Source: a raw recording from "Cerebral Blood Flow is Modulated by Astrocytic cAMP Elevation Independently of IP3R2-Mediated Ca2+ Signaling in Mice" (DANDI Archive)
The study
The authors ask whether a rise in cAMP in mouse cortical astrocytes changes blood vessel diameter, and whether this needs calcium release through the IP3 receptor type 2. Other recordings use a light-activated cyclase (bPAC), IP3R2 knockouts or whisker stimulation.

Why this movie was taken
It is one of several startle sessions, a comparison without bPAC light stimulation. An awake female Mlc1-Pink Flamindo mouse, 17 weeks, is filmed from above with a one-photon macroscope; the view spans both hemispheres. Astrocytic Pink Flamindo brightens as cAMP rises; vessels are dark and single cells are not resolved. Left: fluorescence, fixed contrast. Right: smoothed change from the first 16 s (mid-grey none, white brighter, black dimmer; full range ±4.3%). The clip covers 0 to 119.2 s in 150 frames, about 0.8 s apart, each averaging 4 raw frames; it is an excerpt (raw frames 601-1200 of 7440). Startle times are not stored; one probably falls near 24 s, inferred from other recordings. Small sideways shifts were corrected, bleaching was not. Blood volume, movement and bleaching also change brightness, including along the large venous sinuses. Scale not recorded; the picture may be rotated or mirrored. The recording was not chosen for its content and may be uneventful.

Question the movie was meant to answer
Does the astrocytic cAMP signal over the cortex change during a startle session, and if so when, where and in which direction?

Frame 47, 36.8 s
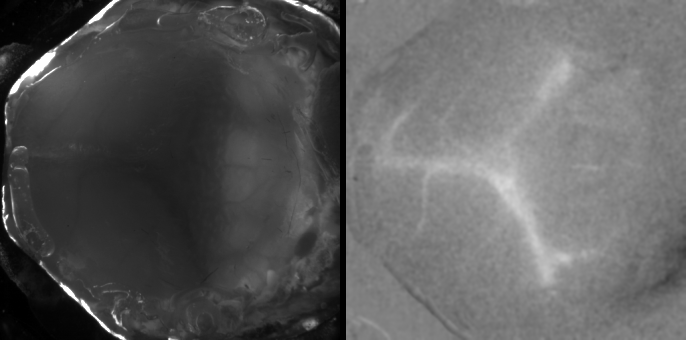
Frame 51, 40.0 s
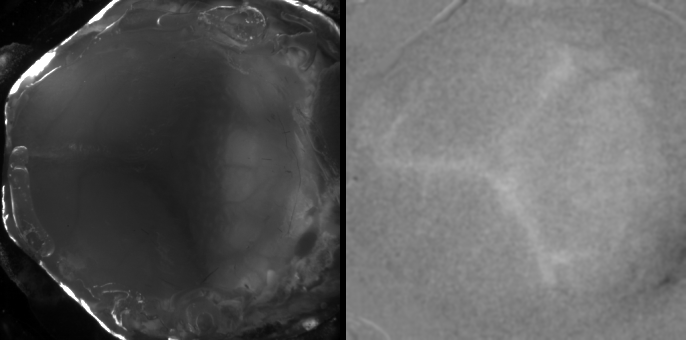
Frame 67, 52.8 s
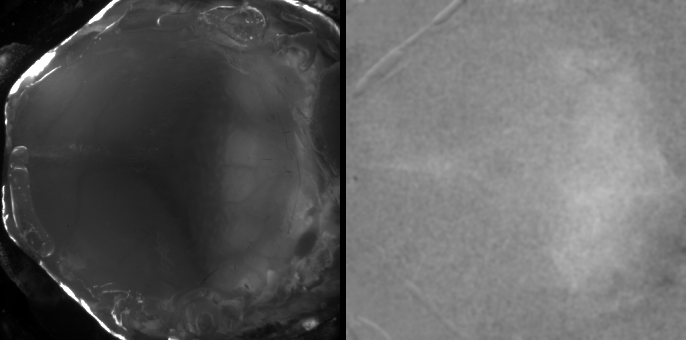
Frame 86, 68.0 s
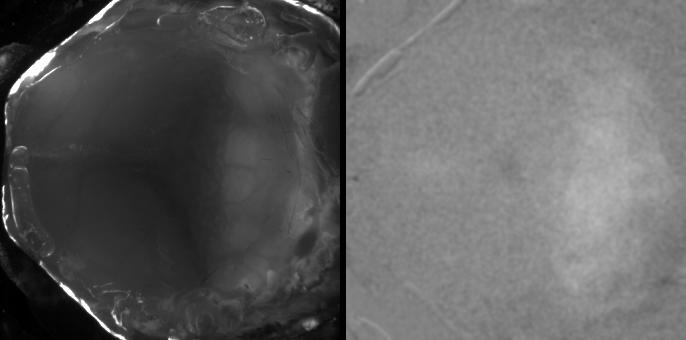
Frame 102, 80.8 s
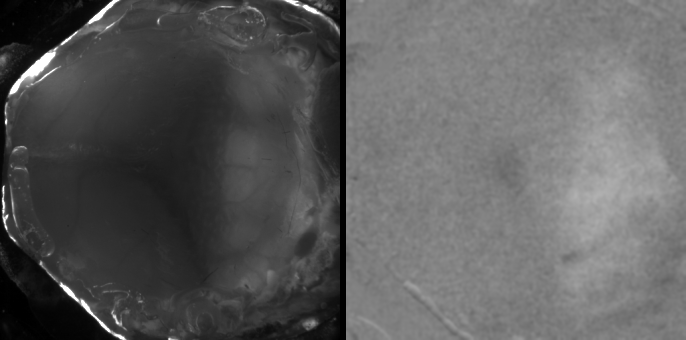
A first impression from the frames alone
Slow gain lasting over a minute, several times larger behind the transverse sinuses than over cortex. Seen: the pallor starts near 36 s as the vein pattern fades, is clear by 50 s, peaks at about 1.45% near 60 s, holds to about 78 s and returns unevenly to baseline by about 112 s. Cortex gains only 0.2 to 0.4% and loses it by about 81 s. The front border of the pallor stays close to the border of the brighter tissue while the rim edges change independently, which weakens simple displacement. My earlier notes say four other mice show a larger posterior gain after the same time. Established: noradrenaline can raise cAMP slowly through beta receptors, and Bergmann glia express MLC1 strongly. Inference: cerebellar glia may raise cAMP more, or for longer, than cortical astrocytes after arousal. The main rival is a prolonged fall in tissue blood or a change in its oxygenation, supported by reversals within seconds and by a partly shared fall with cortex near 80 s. The trigger is also unsure: jolts came at 9.6, 18.4 and 23.2 s, so the gain could follow any one of them or their sum.

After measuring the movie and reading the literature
Slow glow behind transverse sinuses after a startle
After a sudden jolt, tissue at the back of the brain, probably cerebellum, brightened more than the cortex for about a minute in a sensor of the messenger cAMP in all five mice seen (one jolt each), but there was no blood-corrected or cAMP-blind control, so a blood signal could still explain it.

The tests that would decide between cAMP and blood, a haemoglobin channel and a cAMP-blind red protein, do not exist in this dataset as supplied. What is firm is the observation.

After a jolt at 23-29 s, two events follow. The first is quick: the venous sinuses and then finer veins pale, most likely as blood leaves them. The second is slow. Tissue behind the transverse sinuses, probably cerebellum, reaches half its gain near 39 s, peaks at about 1.5% near 62 s and is half gone by 99 s. Cortex gains about 0.3%, hardly more than the rim. In 5 of 5 mice, one jolt each, the posterior gain exceeds the cortical one. It is not always the brightest place: in two mice the sinus confluence is brighter. Smoothing, baseline choice, frame averaging and in-plane shift do not produce it.

Blood is the main rival. At 34-40 s vessels gain more than the tissue between them, clearly in three of five mice. At the peak of the slow gain no mouse shows this excess, and one shows a clear opposite sign. So the gain is diffuse, without the vessel imprint of the earlier event. In the main movie the confluence is also almost back to baseline while the tissue is near its peak. These favour a signal inside cells.

Several measurements go the other way. The later negative vessel sign does not follow the gain and may mean vessel widening or slight refocus. In 16130216 the vessel imprint lasts to 40-50 s. In four of five mice sinus and tissue decay together, and in the four mice other than the main one the jolt response predicts 40-55% of the gain. Two mice peak 10-18 s after the jolt, faster than the 33 s reported for cortical astrocyte cAMP. Offset subtraction lowers the regional ratio to about 3 in two mice. I therefore put cAMP at 45%, blood or oxygenation at 35%, and focus, pressure or pH at 20%.

The nearest paper opened, PMC6981284, found no detectable cortical cAMP rise after air-puff startle with the same sensor, and slow rises after foot shock or noradrenergic stimulation. Bergmann glia respond to air puffs through noradrenaline, measured as calcium (PMC7710743). A posterior cAMP counterpart was not found in my searches; the source paper could not be read.

Cell type, region, noradrenaline and receptor are inferred. The same startle with a cAMP-insensitive protein and haemoglobin reflectance would decide.

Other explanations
(1) Prolonged fall in capillary blood volume, or better oxygenation: about 35%. For: a real blood phase precedes it; sinus and posterior decay together in four of five; vessels and tissue gain about equally at peak in four of five; 16130216 reverses within seconds at 68-72 s; at 560 nm deoxyhaemoglobin absorbs more than oxyhaemoglobin (established knowledge). Against: no excess in visible vessels at peak in any mouse, although the same test sees the earlier blood phase in three; main confluence near baseline. Capillary-only change is not excluded.
(2) Axial movement, focus or pressure: about 12%. For: fine posterior contrast rises by up to 1.3% in main and 2.3% in 16130216 at 64-78 s, above baseline scatter, so some refocus is possible. Against: it is about 0.1% in 16130212 and -0.4% in 16130206, which also gain; no in-plane shift in five of five.
(3) pH or another non-cAMP sensor change: about 8%, untested.
(4) A separate question, the regional RATIO: a larger share of posterior light may be indicator, with equal cAMP everywhere. About 40%. Against: main left cortex (4383) and posterior box (4760) are nearly equally bright yet gain 0.27 and 1.3%. For: bone and autofluorescence are unknown; subtracting an approximate offset lowers the ratio to 2.6 and 3.3 in two mice (4.3 and 6.3 in two; undefined in 16130216, whose cortex does not change).
(5) Bleaching or display processing: excluded for the gain.

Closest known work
Nearest: PMC6981284 (passages read). Same indicator, cortical astrocytes, two-photon. Air-puff startle gave no detectable cAMP rise; foot shock did; noradrenergic axon stimulation over 10 s did, blocked by propranolol, time to peak 32.9 s, duration 118.5 s. Same: slow response to arousal, little cortical response to startle. Differs: no region behind the sinuses in the passages read. Left as new: a larger slow sensor signal behind the transverse sinuses after one startle.
PMC7710743 (passages read): locomotion and air puff activate Bergmann glia through noradrenaline and alpha-1A receptors in awake mice. Similar trigger and possibly cells; calcium, not cAMP.
PMC5544736 (passages read): sensor description, cAMP elevation in cortical astrocytes in vivo; the passages read do not report startle or cerebellum.
PMC10487464 (passages read): optogenetic astrocyte calcium and vessel diameter; suggests vascular responses to visible LED light reflect startle-related activity.
PMC4804173 (one passage read): transcranial astrocyte calcium imaging over cortex.
Searches for cAMP in cerebellar glia in vivo returned nothing comparable in titles or openings.

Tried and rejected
In-plane displacement (rejected in five of five). Baseline choice and right-panel processing (rejected). Brightness alone as the cause of the ratio: main argues against a simple version, but no common background fits all mice. Scaled copy of the jolt response: fails in main, explains 40-55% in the other four. My first draft used the late (64-78 s) vessel sign as support for cAMP; a check shows it does not follow the gain, so I now use only the loss of the early imprint and have lowered the probability. My first draft also called the posterior gain the largest place in all movies and the vessel contrast evidence against refocus; both are withdrawn. Vessel correlation was first computed without a null, then against shifted maps. Not run: haemoglobin correction, cAMP-blind control, receptor block, averaging over later startles (not in the excerpt), identification of the region (cerebellum or inferior colliculus).

